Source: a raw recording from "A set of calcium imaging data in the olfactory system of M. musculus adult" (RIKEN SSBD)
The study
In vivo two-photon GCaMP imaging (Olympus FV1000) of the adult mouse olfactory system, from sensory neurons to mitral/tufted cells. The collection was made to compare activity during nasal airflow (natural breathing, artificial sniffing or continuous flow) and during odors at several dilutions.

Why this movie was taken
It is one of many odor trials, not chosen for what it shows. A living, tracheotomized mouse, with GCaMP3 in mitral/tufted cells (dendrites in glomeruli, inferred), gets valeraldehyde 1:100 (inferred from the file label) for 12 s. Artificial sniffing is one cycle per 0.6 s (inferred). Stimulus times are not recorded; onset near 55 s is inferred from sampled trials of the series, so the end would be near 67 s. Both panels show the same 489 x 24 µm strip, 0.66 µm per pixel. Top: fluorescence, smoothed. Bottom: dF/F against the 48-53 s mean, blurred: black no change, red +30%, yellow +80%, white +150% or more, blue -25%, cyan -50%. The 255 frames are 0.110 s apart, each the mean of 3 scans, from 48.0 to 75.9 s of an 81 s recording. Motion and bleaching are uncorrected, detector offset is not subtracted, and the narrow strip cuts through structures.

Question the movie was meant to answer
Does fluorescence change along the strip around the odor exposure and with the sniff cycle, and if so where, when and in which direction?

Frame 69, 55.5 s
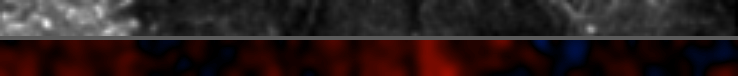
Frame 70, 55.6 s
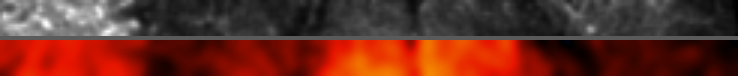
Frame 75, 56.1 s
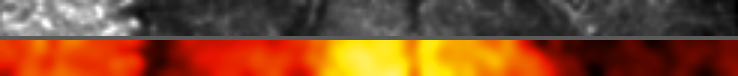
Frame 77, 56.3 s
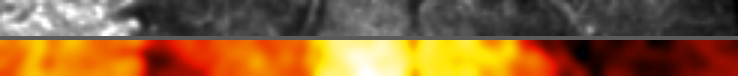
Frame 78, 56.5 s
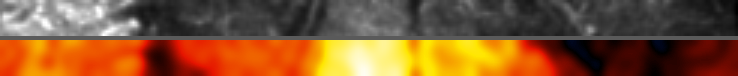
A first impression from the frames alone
One odor-responsive compartment hides two domains; the side that responds first is also the side that rebounds. Seen: at 55.5 s the only clear early rise is a 20-25 µm patch on the gap side of the partner compartment, one frame before the rest. During odor the two parts rise together and look like one glomerulus. After odor they split: from 68.7 s to the end the gap-side 35-40 µm is raised (sniff peaks near +40%), with a sharp border inside the former compartment, while the far part is only weakly raised. The early patch lies inside the part that rebounds. Inference: two adjacent glomeruli or sister-dendrite groups share the odor response but differ in sensitivity or inhibition. A lower threshold would explain both an earlier start and a response to traces of odor left afterwards. The notes treat early onset and late rise separately; linking them is new here.

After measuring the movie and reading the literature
Two neighboring odor-response patches split after the odor
In four repeats in a mouse's smell center, the inner 40 micrometers of what looks like one odor-responsive patch became active again with each sniff after the odor, about twice as strongly for its size as the part beside it, but whether the two parts are separate units is untested and an earlier start was tiny and inconsistent.

The strip crosses mitral/tufted dendrites in several odor-responsive compartments. Beside the strongest, across a dark gap, lies the partner compartment that the first reader divided in two.

The unequal rebound is real in 4 of 4 trials. After valeraldehyde the gap-side 40 um is active again with each sniff, at 0.42-0.45 of its early odor response against 0.17-0.26 beyond x = 471-473 px.

Two tests went against the strongest reading. Resting and odor-evoked fluorescence already step at that border by 1.4 to 1.95-fold, so it is not revealed only after odor. And after sniff and slow trends are removed, pixel correlations show no repeatable border there in 4 of 4 trials, though the same test finds the dark gap every time. Near-equal sniff phase and a post-odor correlation of 0.92-0.95 also favor shared drive or shared light. Two touching glomeruli remain the simplest single reading, at about 50%; overlapping light and sister-dendrite groups are not excluded. Anatomy, blanks and dilutions were not available.

The early patch exceeds baseline noise, but it is mostly a larger response caught at the start of its rise. Scaled to its own peak, the near part leads by 12-24 ms in 3 of 4 trials and not in movie 6, with no clear step at the rebound border. Late-odor sniff phase has the far part slightly earlier in 4 of 4. A thin process at x = 306 starts late yet rebounds in 4 of 4. Across the strip onset and rebound do anticorrelate, but over dependent bins. A common lower threshold is therefore not shown.

The rebound is not a simple tail: the near part reaches baseline about 0.7 s after the last odor-driven response, then regrows over later sniffs. Its cause is untested. Residual odor would need a gap in delivery or brief inhibition as well.

Data handling could shape some of this. Blur of 4 um widens borders, so it cannot make a sharp one; three-scan averaging makes a 15 ms lead rest on interpolation; unsubtracted offset lowers dF/F where resting light is dim, which favors near over far, but the ratios used here cancel a fixed offset. The narrow strip hides true outlines, and the excerpt ends at 75.9 s, so the rebound's end is unseen. Image shifts are below 2 px.

The nearest opened work reports glomerulus-specific latencies and glomerulus-specific post-odor decay. The source paper could not be read. What is left is a reproducible, probably ordinary difference between adjacent patches in one field.

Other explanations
1. Far part mixes light from the near domain (out of focus or scattered) with another source: about 25%. For: far post-odor trace is nearly a scaled near trace (r 0.92-0.95), no residual-correlation border. Against: far has its own local peak near x = 505; the domain edge at x = 413 is sharp.

2. Subdomains (sister dendrites) of one glomerulus: about 20%. For: shared phase and correlation. Against: step in resting brightness, though that could be unequal indicator. Not excluded.

3. Motion or focus: about 3-5%. X shifts -0.4 to 1.9 px over the four movies; a 1 px shift predicts dF up to about 0.004 at the border, against a post-odor near dF of about 0.06. A slow focus change is not excluded as a contributor to level, but would not by itself triple the sniff-locked amplitude in the main movie (0.0076 to 0.0219). The same change is 0.0040 to 0.0207, 0.0088 to 0.0234 and 0.0081 to 0.0231 in the others.

4. Early patch as 110 ms sampling of a slightly faster, larger rise: about 75% for the onset part.

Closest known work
Nearest opened: PMC6397951 (passages): onset latency of juxtaglomerular cells is glomerulus-specific, with trial-to-trial scatter larger than scatter between cells. Same: timing belongs to the glomerulus. Differs: interneurons; no after-odor link in the passages read.

- PMC8059884 (opened, passages): glutamate drive onto M/T dendrites differs by glomerulus and may return slowly after offset. Differs: 2 s odor, glutamate sensor; no dip and regrowth in passages read.
- PMC3578271 (opened, passages): transient OFF responses in juxtaglomerular neurons. Differs: cells, not sniff-locked dendritic signal.
- PMC7073388 (opened, passages): homologous glomerular pairs share latency but differ in respiration-locked fluctuation; not touching domains.
- PMC7378796 (opened, passages): sniff-locked M/T GCaMP.
- PMC9352350 (opened, one caption): neighboring glomeruli answer structurally similar odorants.
- PMC8270923 (not opened, abstract): unlike activity within single Xenopus glomeruli, presynaptic.
- PMC11908152, PMC6768483, PMC4585128 (opened by keyword): no post-odor rebound found.

Left as new: only this particular sharp within-compartment difference in sniff-locked after-odor activity, following a dip, in one strip.

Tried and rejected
- Residual pixel-correlation border at x = 473: absent in 4 of 4, while the dark gap at 413 is found in 4 of 4.
- Raw post-odor correlation border: ends at about 515, not 473.
- Early patch as reliable first responder: absent in movie 6; 12-24 ms in the other three; phase opposite in 4 of 4.
- 'Early means rebound' as a rule: the late thin process rebounds.
- Motion: shifts too small.
- Gray-panel dF/F: rejected, since its black point inflates percentages about threefold or more.

